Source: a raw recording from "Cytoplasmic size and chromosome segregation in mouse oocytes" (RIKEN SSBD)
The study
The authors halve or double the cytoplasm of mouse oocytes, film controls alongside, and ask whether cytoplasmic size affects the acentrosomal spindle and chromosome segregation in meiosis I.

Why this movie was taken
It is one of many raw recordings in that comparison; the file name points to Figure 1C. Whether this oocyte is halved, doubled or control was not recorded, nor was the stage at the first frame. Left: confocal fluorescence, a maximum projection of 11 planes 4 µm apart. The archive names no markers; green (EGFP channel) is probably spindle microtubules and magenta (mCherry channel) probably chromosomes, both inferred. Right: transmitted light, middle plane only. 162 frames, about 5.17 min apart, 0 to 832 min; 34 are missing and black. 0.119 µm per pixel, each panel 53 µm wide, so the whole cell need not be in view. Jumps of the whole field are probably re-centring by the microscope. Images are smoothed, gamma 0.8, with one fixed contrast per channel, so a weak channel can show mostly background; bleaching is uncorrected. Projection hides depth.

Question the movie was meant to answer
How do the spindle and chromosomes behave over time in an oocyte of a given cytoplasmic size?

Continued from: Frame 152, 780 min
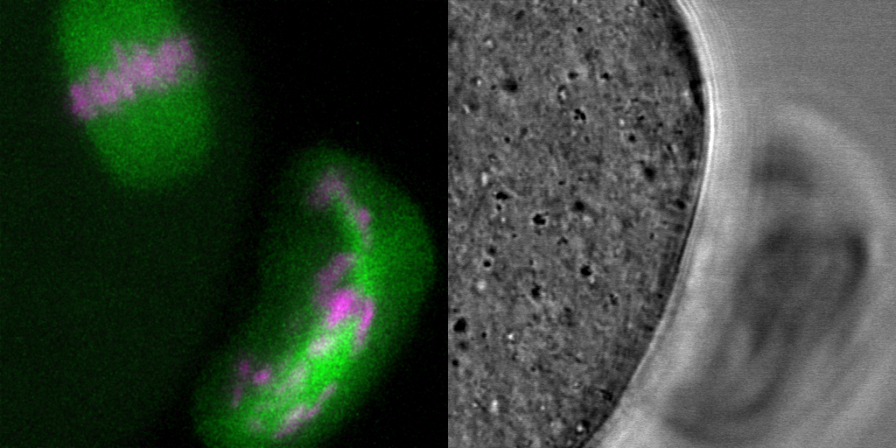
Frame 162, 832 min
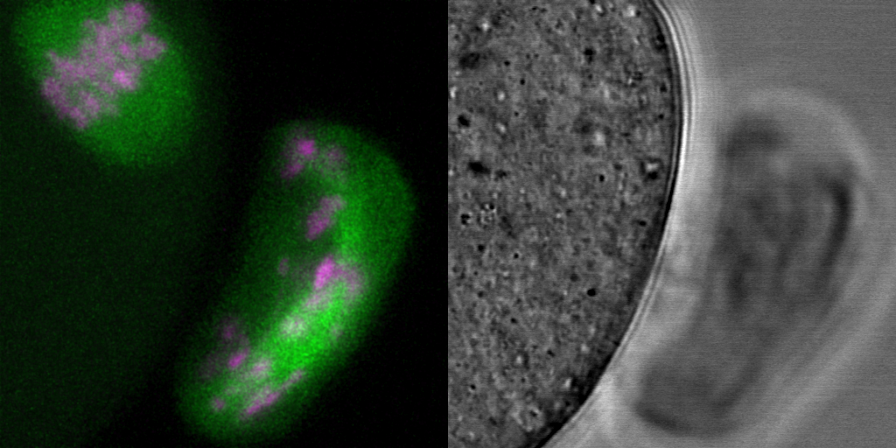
The oocyte remains in metaphase II, with no sister separation 88 minutes after its plate came into view, so arrest is now better supported. Both poles are visible at 822 min, giving a spindle about 26–28 µm long and 18 µm wide.

The plate broadens from about 5 to 7–8 µm while still 14–17 µm long, and individual chromosomes become distinct. The spindle axis also turns by about 20°, while the polar body hardly does. The spindle is therefore probably tilting in depth: about 10–15° would expose enough of the plate's face to explain the widening, with almost no foreshortening. Loosened alignment remains possible, but two sets never form, so this is not anaphase II.

The polar body keeps its bundle and unaligned chromosomes, as it has for hours; shifts among these probably reflect depth.

The oocyte's arc again implies about 100 µm, as expected for doubled volume. With two nuclei and about twice the usual bivalents at the start, it is best read as two oocytes fused, with cytoplasm and chromosomes doubled together. Meiosis I finished without a visible laggard, though unresolved chromosomes prevent excluding errors, and this egg probably holds about 40 chromosomes instead of 20.

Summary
This mouse oocyte starts with two abutting nuclei, each with its own nucleolus, and completes meiosis I on one shared spindle. Both nuclei break down between 31 and 41 min, probably through Cdk1 activation, leaving two chromatin clusters. Microtubules appear between them, then surround about 35 resolvable bivalents, against 20 in a normal oocyte, in an elongated mass about 45 µm long by 109 min. It becomes a bipolar, broad-poled spindle by 186 min and shortens to about 28 µm before anaphase as bivalents congress. Homologues separate between 398 and 413 min and reach about 35 µm apart by 444 min, by poleward movement plus about 12 µm of spindle elongation. Meanwhile the side-lying spindle turns and a contractile ring, probably actomyosin, cuts off a polar body; the neck is 3 µm wide at 491 min and no link is visible at 522 min. No nucleus visibly reforms. Oocyte chromosomes scatter in prometaphase II, then appear aligned on a metaphase II spindle at 744 min, which persists to 832 min. The polar body's chromosomes never align.

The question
The movie answers partly. It shows spindle and chromosome behaviour well: bivalents spread at 109 min, congression from 160 to 295 min, anaphase without a visible laggard at 413 min, cytokinesis from 419 to 522 min and metaphase II from 744 to 832 min. Size is fairly clear, though the whole cell is never in view: cytoplasm filled a field 75 µm across its diagonal, which argues against halving, and long arcs late on fit about 100 µm, as doubling predicts. Tighter arcs of about 60 µm arose where the spindle bulged the cortex. But chromosomes are doubled too, so the nucleus-to-cytoplasm ratio is probably near normal and this oocyte does not test enlarged cytoplasm alone. Anaphase about six hours after breakdown is no later than the 6.6–7 hours of three other recordings of unstated class. Segregation errors cannot be excluded.

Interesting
1. Two nuclei build one spindle and one plate. Before anaphase it is about 28 by 23 µm, while three other oocytes with about 20 bivalents have spindles 15–19 µm wide. Chromosome number may set width more than length, as in fused mouse blastomeres (PMC4757572). I am confident of two nuclei and extra chromosomes; that the cell came from fusing two nucleated oocytes is probable. Test by comparing doubled oocytes with one and with two nuclei, counting kinetochores.

2. The spindle enters anaphase side-on to the cortex, which bulges on both sides of a cleft at 419 min before one bulge wins. Another oocyte of this dataset shows the same paired bulges, and meiosis II spindles do so at anaphase, as RhoA furrowing and Ran/Cdc42 attraction oppose each other (PMC8448345). Late rotation may rescue asymmetric division here. I am confident of the bulges, less of rotation versus rolling. Test with labelled cortical actin and myosin and whole-cell 3D imaging.

3. The polar body, about 39 by 22 µm, keeps a thick microtubule bundle and unaligned chromosomes for hours while the oocyte aligns its own. Another recording's polar body also keeps scattered chromosomes, so this failure needs no doubling; too few pole or congression factors is a guess. Test by labelling organising centres and injecting oocyte cytoplasm.

